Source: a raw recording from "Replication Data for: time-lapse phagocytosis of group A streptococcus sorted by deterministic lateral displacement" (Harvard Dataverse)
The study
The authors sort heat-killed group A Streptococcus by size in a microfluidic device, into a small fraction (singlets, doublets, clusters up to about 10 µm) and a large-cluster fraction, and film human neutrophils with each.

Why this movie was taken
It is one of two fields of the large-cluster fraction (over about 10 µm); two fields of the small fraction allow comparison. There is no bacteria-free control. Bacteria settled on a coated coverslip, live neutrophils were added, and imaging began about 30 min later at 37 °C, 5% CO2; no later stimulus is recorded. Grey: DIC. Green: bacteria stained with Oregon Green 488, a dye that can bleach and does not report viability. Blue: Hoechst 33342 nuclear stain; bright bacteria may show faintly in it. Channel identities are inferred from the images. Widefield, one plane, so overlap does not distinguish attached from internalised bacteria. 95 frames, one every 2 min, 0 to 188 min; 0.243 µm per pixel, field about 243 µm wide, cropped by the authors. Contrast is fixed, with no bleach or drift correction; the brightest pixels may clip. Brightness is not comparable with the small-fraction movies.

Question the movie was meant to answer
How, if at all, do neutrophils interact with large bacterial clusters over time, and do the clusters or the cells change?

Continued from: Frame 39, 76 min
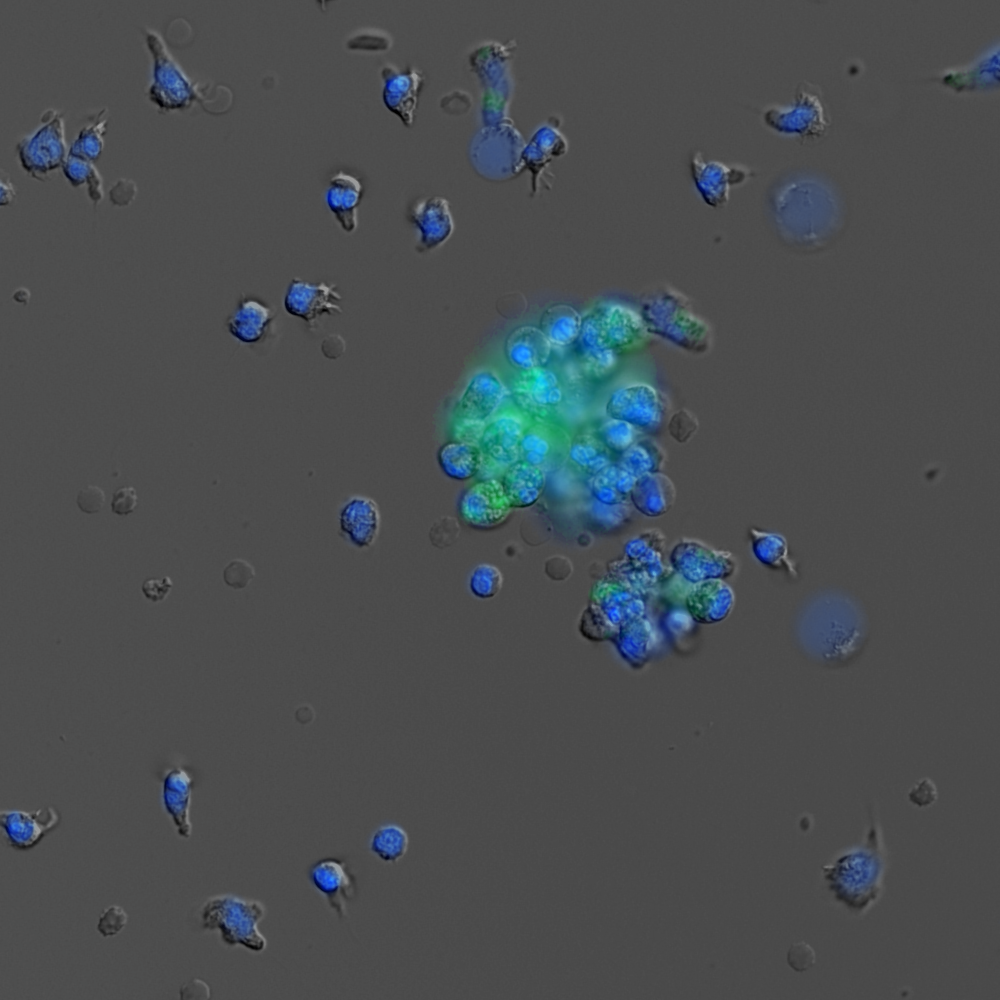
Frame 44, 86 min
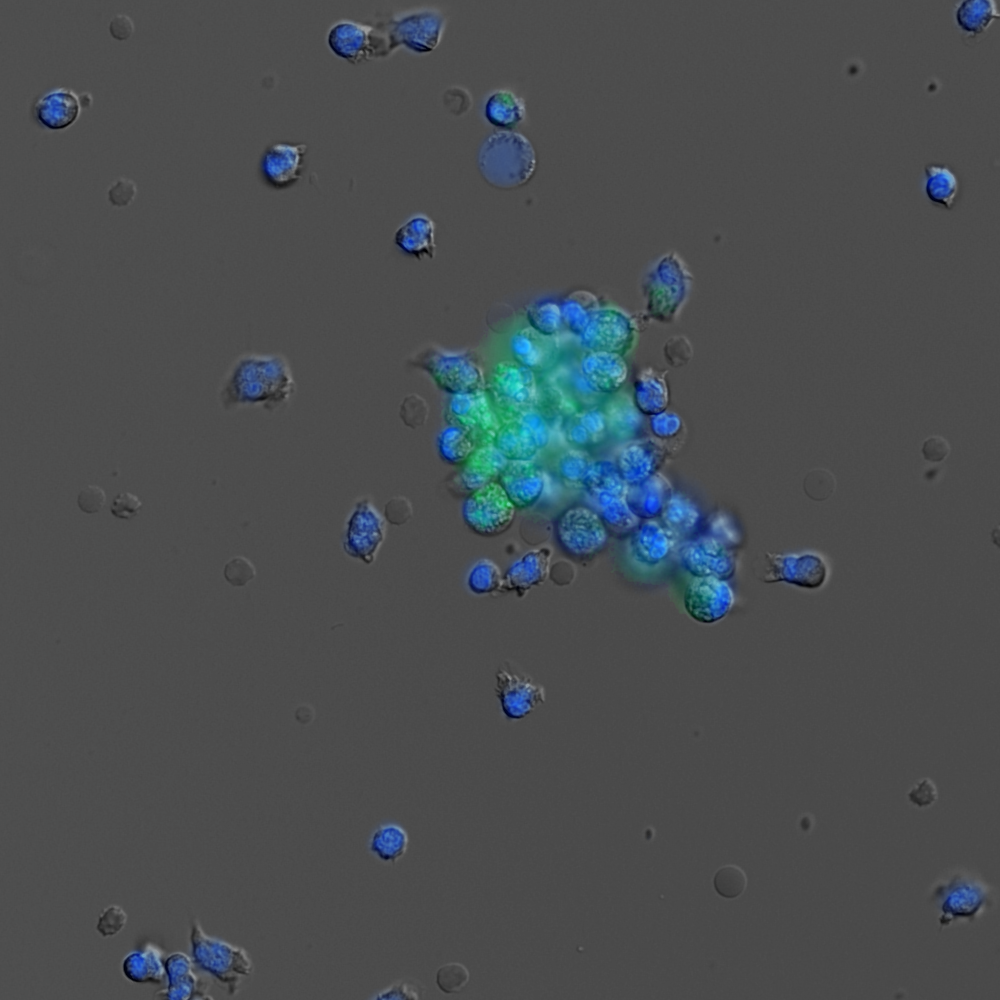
The two neutrophil-covered masses join again, so their earlier parting was reversible. At 80 min the main cluster's lower cells nearly touch the smaller mass; by 82 min a cellular bridge closes the gap. By 86 min the smaller mass's lower cells have drawn roughly 10 µm inward, while a brightly labelled outer cell barely moves. Adhesive contacts and traction probably pull them together, although passive tipping could contribute.

The labelled cell at the upper edge draws off by only about 6 µm and stays tethered: at 86 min a thin, beaded strand, probably a retraction fibre, still reaches the cluster. On the opposite flank, a labelled neutrophil becomes ruffled and points outward, possibly starting to leave. Meanwhile a recruit reaches the right flank beside a pale, possibly dying cell. The core persists.

Visiting neutrophils leave the swollen cell intact beside the first carrier, which rounds up, so contact is not leading to engulfment. The two swollen cells seen at 76 min have left their positions by 78 min, confirming they were loose.

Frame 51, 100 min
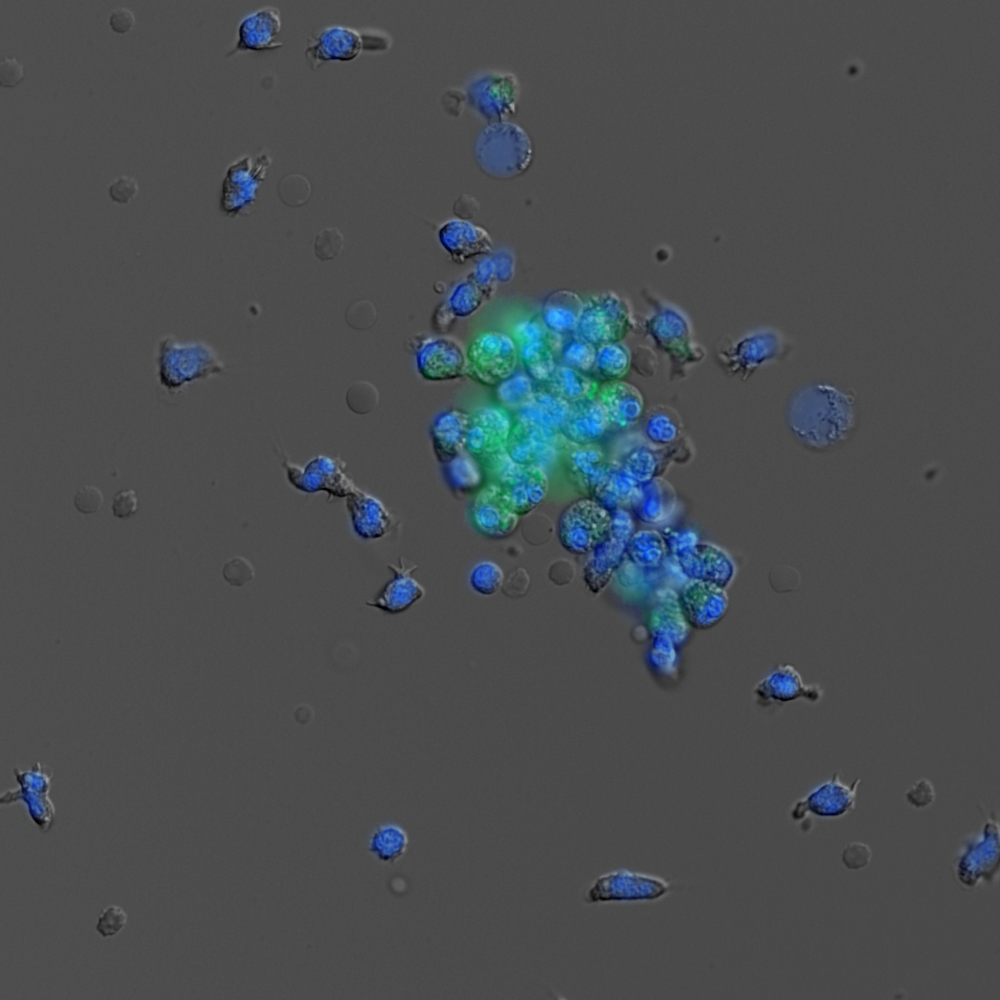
Attachment is now winning over departure: labelled neutrophils stay tied to the joined masses. The upper-edge cell rounds and spreads repeatedly but remains within about 15 µm, and the opposite labelled cell stretches outward, then rounds up at the edge by 98 min. Adhesion probably balances their outward traction.

More rounded cells with speckled Oregon Green resolve around the main cluster, including its right flank, consistent with continued sharing of bacteria, although changing focus could expose existing loads. The blurred core persists. The smaller mass extends about 12 µm lower by 100 min through a labelled cell and another beyond it.

Several loaded cells show small, sharp, compact nuclei. Phagocytosis can hasten neutrophil apoptosis in other studies, but focus or nuclear rotation could explain this. The first carrier becomes ruffled again and overlaps its swollen neighbour, which stays intact. Another swollen cell appears right of the cluster, probably drifting.

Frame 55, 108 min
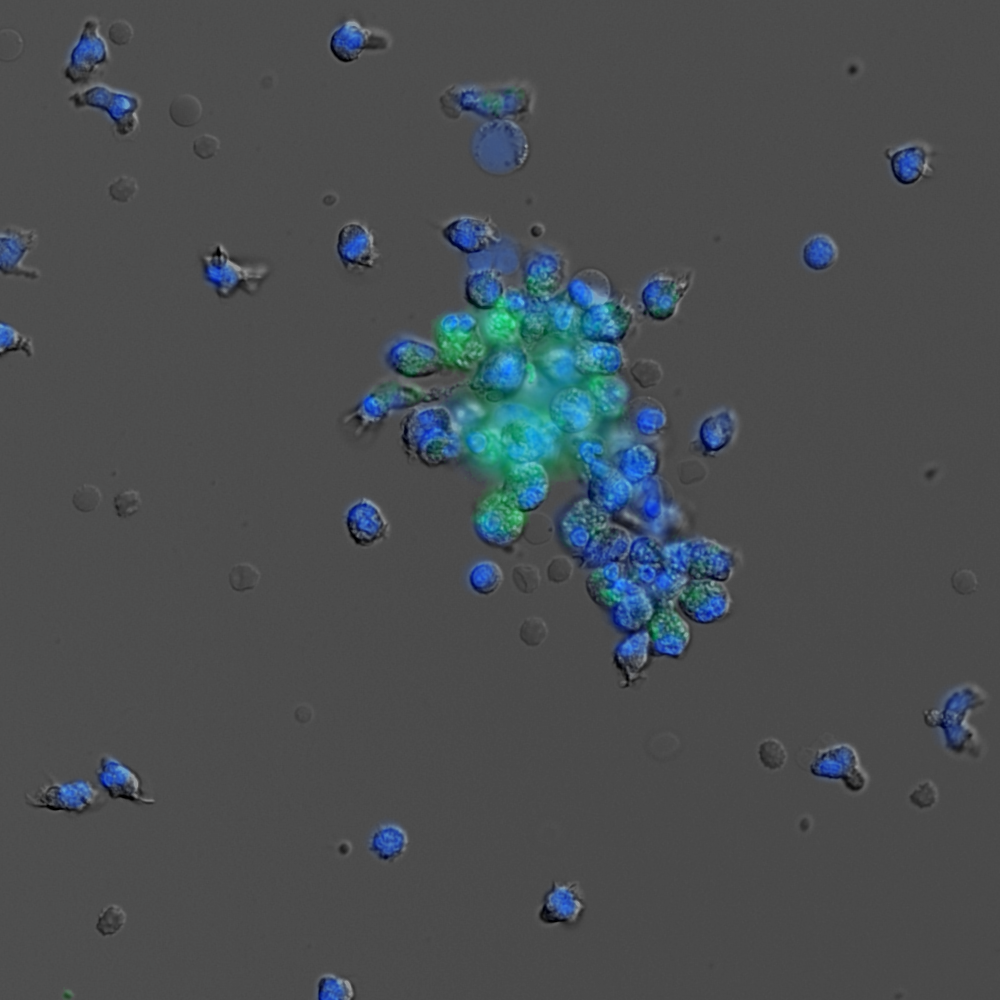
A neutrophil at the main cluster's upper edge is probably dying in place. At 100 min its nucleus is distinctly lobed; through 106-108 min it becomes smooth, broad and dim, about 8 to 12 µm across, while neighbouring cells stay sharp. Chromatin decondensation fits, and would give a local source for the swollen, diffuse-Hoechst cells. Focus could contribute, and no extruded DNA is seen. Another swollen cell drifts past at about 55 µm per frame and is gone by 106 min.

Attachment and departure remain in tension. The upper-right labelled cell swings back to the cluster, trails a thin strand at 106 min, and lies clear but close by 108 min. On the left flank, a broad ruffle at 106 min is followed by a stretched, labelled cell still tethered at its rear, probably hauling outward.

The smaller mass's blurred middle resolves into rounded, speckled cells, consistent with further sharing or settling. The main core's glow persists. The first carrier stretches along its swollen neighbour, which remains intact.

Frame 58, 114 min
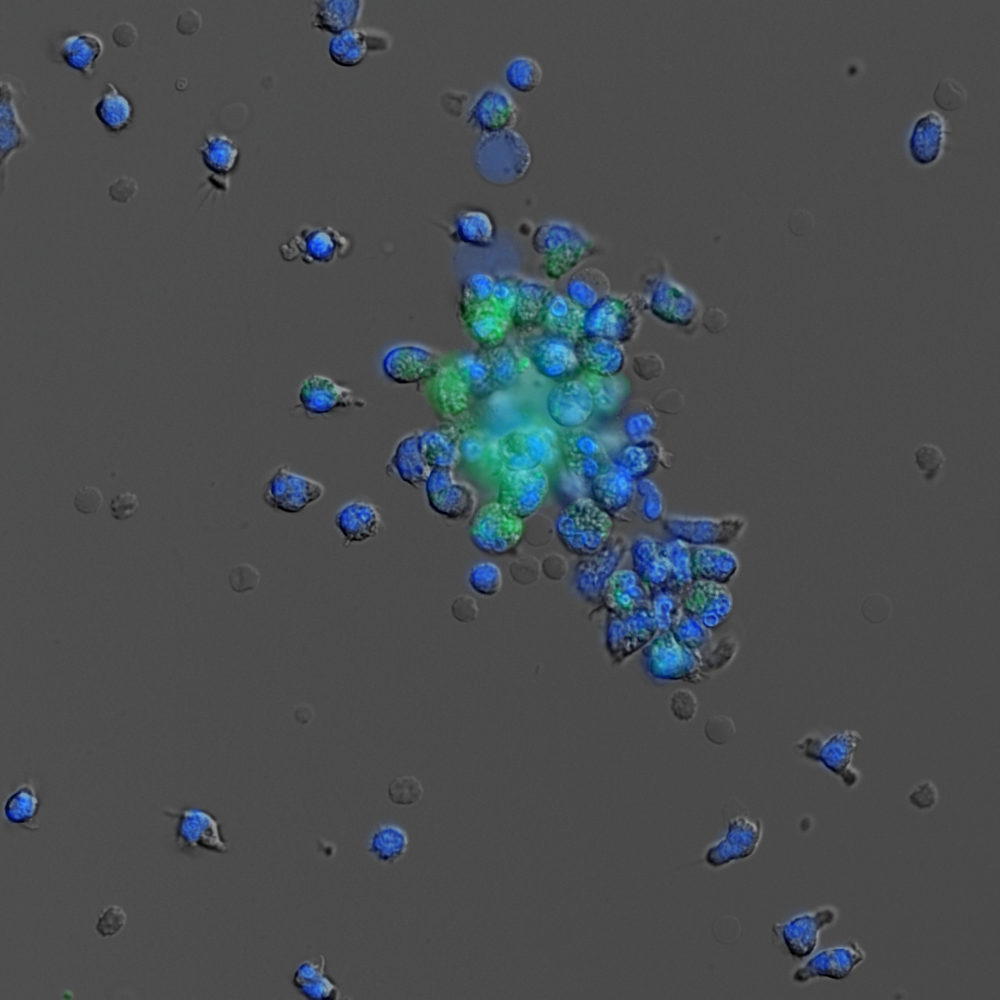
The dying neutrophil's chromatin now bursts outward. Between 108 and 110 min, the two small, rounded lobes at the upper edge give way to a dim, two-part Hoechst cloud, which reaches about 16 µm by 114 min while nuclei touching it stay sharp. That is wider than a neutrophil and hard to explain by focus alone. In known NET formation, the lobed nucleus loses its shape and chromatin swells until it ruptures the cell (PMC6138659), so this is probably NET-like release, although lysis remains possible.

Detachment also gains ground. The tethered, labelled neutrophil on the left flank breaks free: its rear strand thins at 110 min, leaves fragments by 112 min, and by 114 min the cell lies clear with its Oregon Green. Its forward pull has probably overcome rear adhesion, though uptake remains unproven. A neighbour without obvious label leaves the same flank, probably crawling about 15 µm per frame, so contact need not end in capture. A third cell edges off the top, label in its rear.

A neutrophil beside the right flank at 108 min probably joins it by 110 min. The bridge opens to at most a narrow contact; the core's glow persists. A smooth, round nucleated cell drifts to the first carrier, whose swollen neighbour stays intact.

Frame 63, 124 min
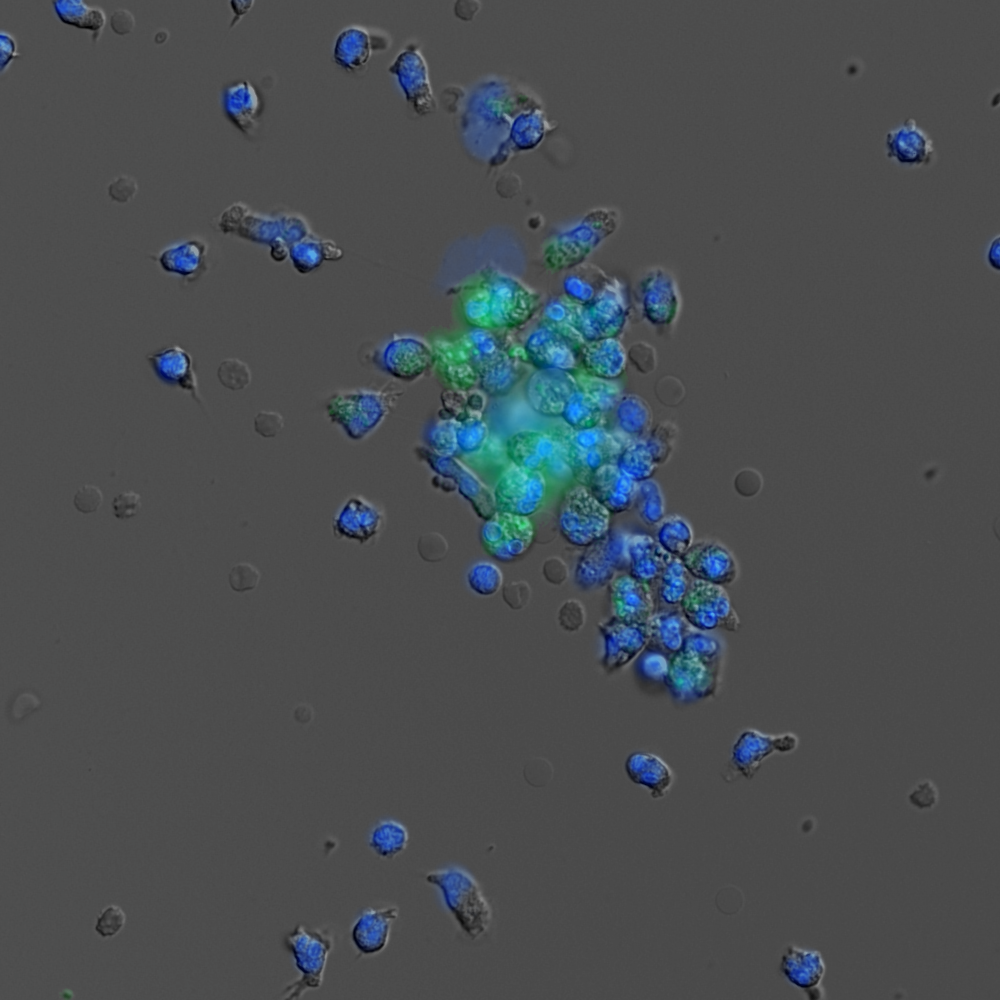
Neutrophils are now blebbing, which could be early apoptosis and differs from the swollen, diffuse-Hoechst cells. On the main cluster's left flank, small round blebs emerge from 118 min beside smooth nuclei and persist in place. A free, unlabelled cell also blebs, so bacterial loading cannot be the only cause.

The Hoechst cloud at the upper edge widens to about 20 µm and is drawn to a point toward a neutrophil leaving the upper-left flank, whose thin trailing strand starts there, so released chromatin probably sticks to passing cells. That neutrophil, without obvious label, reaches the free blebbing cell by about 122 min. By 124 min a stretched neutrophil overlaps it, suggesting clearance of a dying cell, though uptake is unproven.

The first carrier and a newly arrived neutrophil lie over the swollen neighbour by 124 min. Part of its smooth, curved border still shows, so it is covered and perhaps deformed, with no clear sign of rupture.

Escape is not final: the left-flank carrier drifts about 9 µm back toward the bacteria, keeping its label. The top carrier stretches outward but stays close. Cells again span the two masses, and the labelled core persists.

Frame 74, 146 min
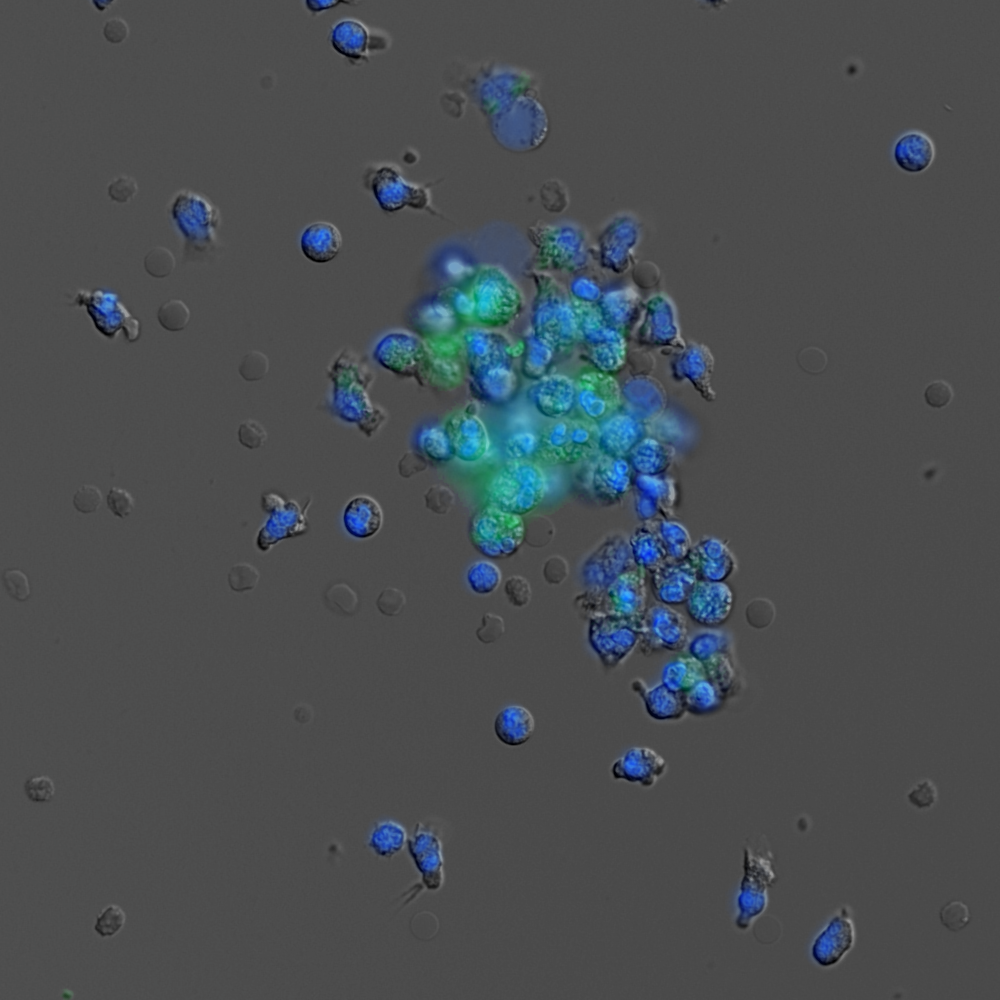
Exchange at the surface continues, but the neutrophils are not dispersing the bacteria: the labelled core persists, and a narrow chain of cells still links the masses at 146 min. The left-flank carrier touches the cluster at 128 min, retreats about 13-15 µm by 138 min, then lingers nearby with its Oregon Green. The top carrier also stays close, so adhesion or local attractants probably limit escape.

Several free, unlabelled neutrophils stop crawling and round up. One stationary cell beside the left flank puts out round blebs at 130-134 min, then is smooth by 142 min, fitting early apoptosis or reversible blebbing. The earlier free blebbing cell also remains as a smooth round cell after its visitor leaves, weakening my clearance idea. On the cluster, the left-flank blebs disappear by about 136 min; shedding, retraction or uptake could explain it.

A pale, round cell attached to the right flank is dying in place: its nucleus expands from about 7 to 10 µm across, losing its lobes until Hoechst nearly fills the unchanged cell outline by 142-146 min. The upper-edge cloud, about 22 µm wide, neither disperses nor is cleared. The first carrier's swollen neighbour, uncovered by 126 min, is still a smooth disc.

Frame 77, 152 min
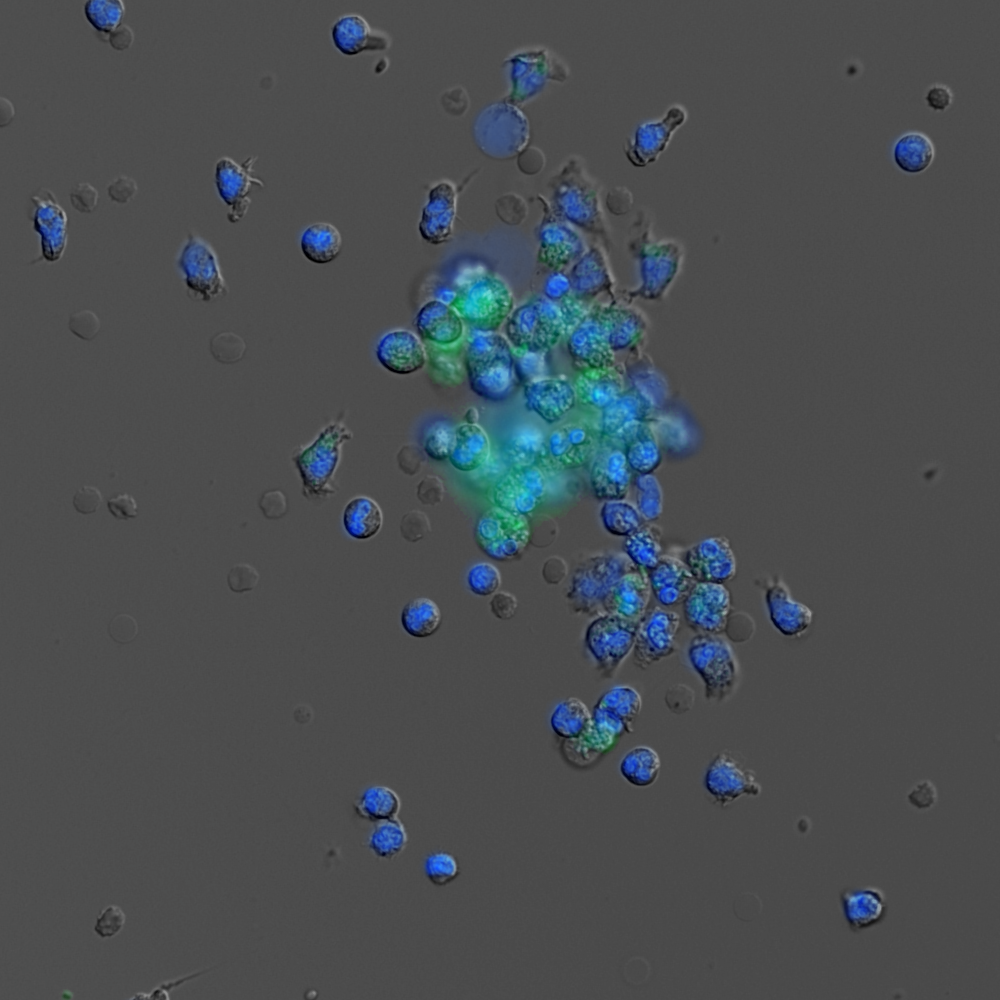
Neutrophils can detach a shared bacterial load as a group, not only one cell at a time. The smaller mass's lower tip, a knot of about four cells around speckled Oregon Green, pulls away. It is still joined at 148 min. At 150 min a ruffled cell stretches out ahead of it, and by 152 min the knot lies clear, having moved roughly 25 µm since 146 min, while the rest of the mass barely shifts. Traction by the stretched cell probably overcame weak contacts with its neighbours. Flow could help, since a free, round cell nearby drifts up to about 20 µm per frame and then stops. A small portion of the bacteria is therefore being dispersed, although the main labelled core persists and a cellular bridge still links the larger masses.

The left-flank carrier moves about 13 µm along and away from the cluster, keeping its label. The first carrier draws off its swollen neighbour to a narrow contact, leaving that cell intact and further weakening engulfment as an explanation.

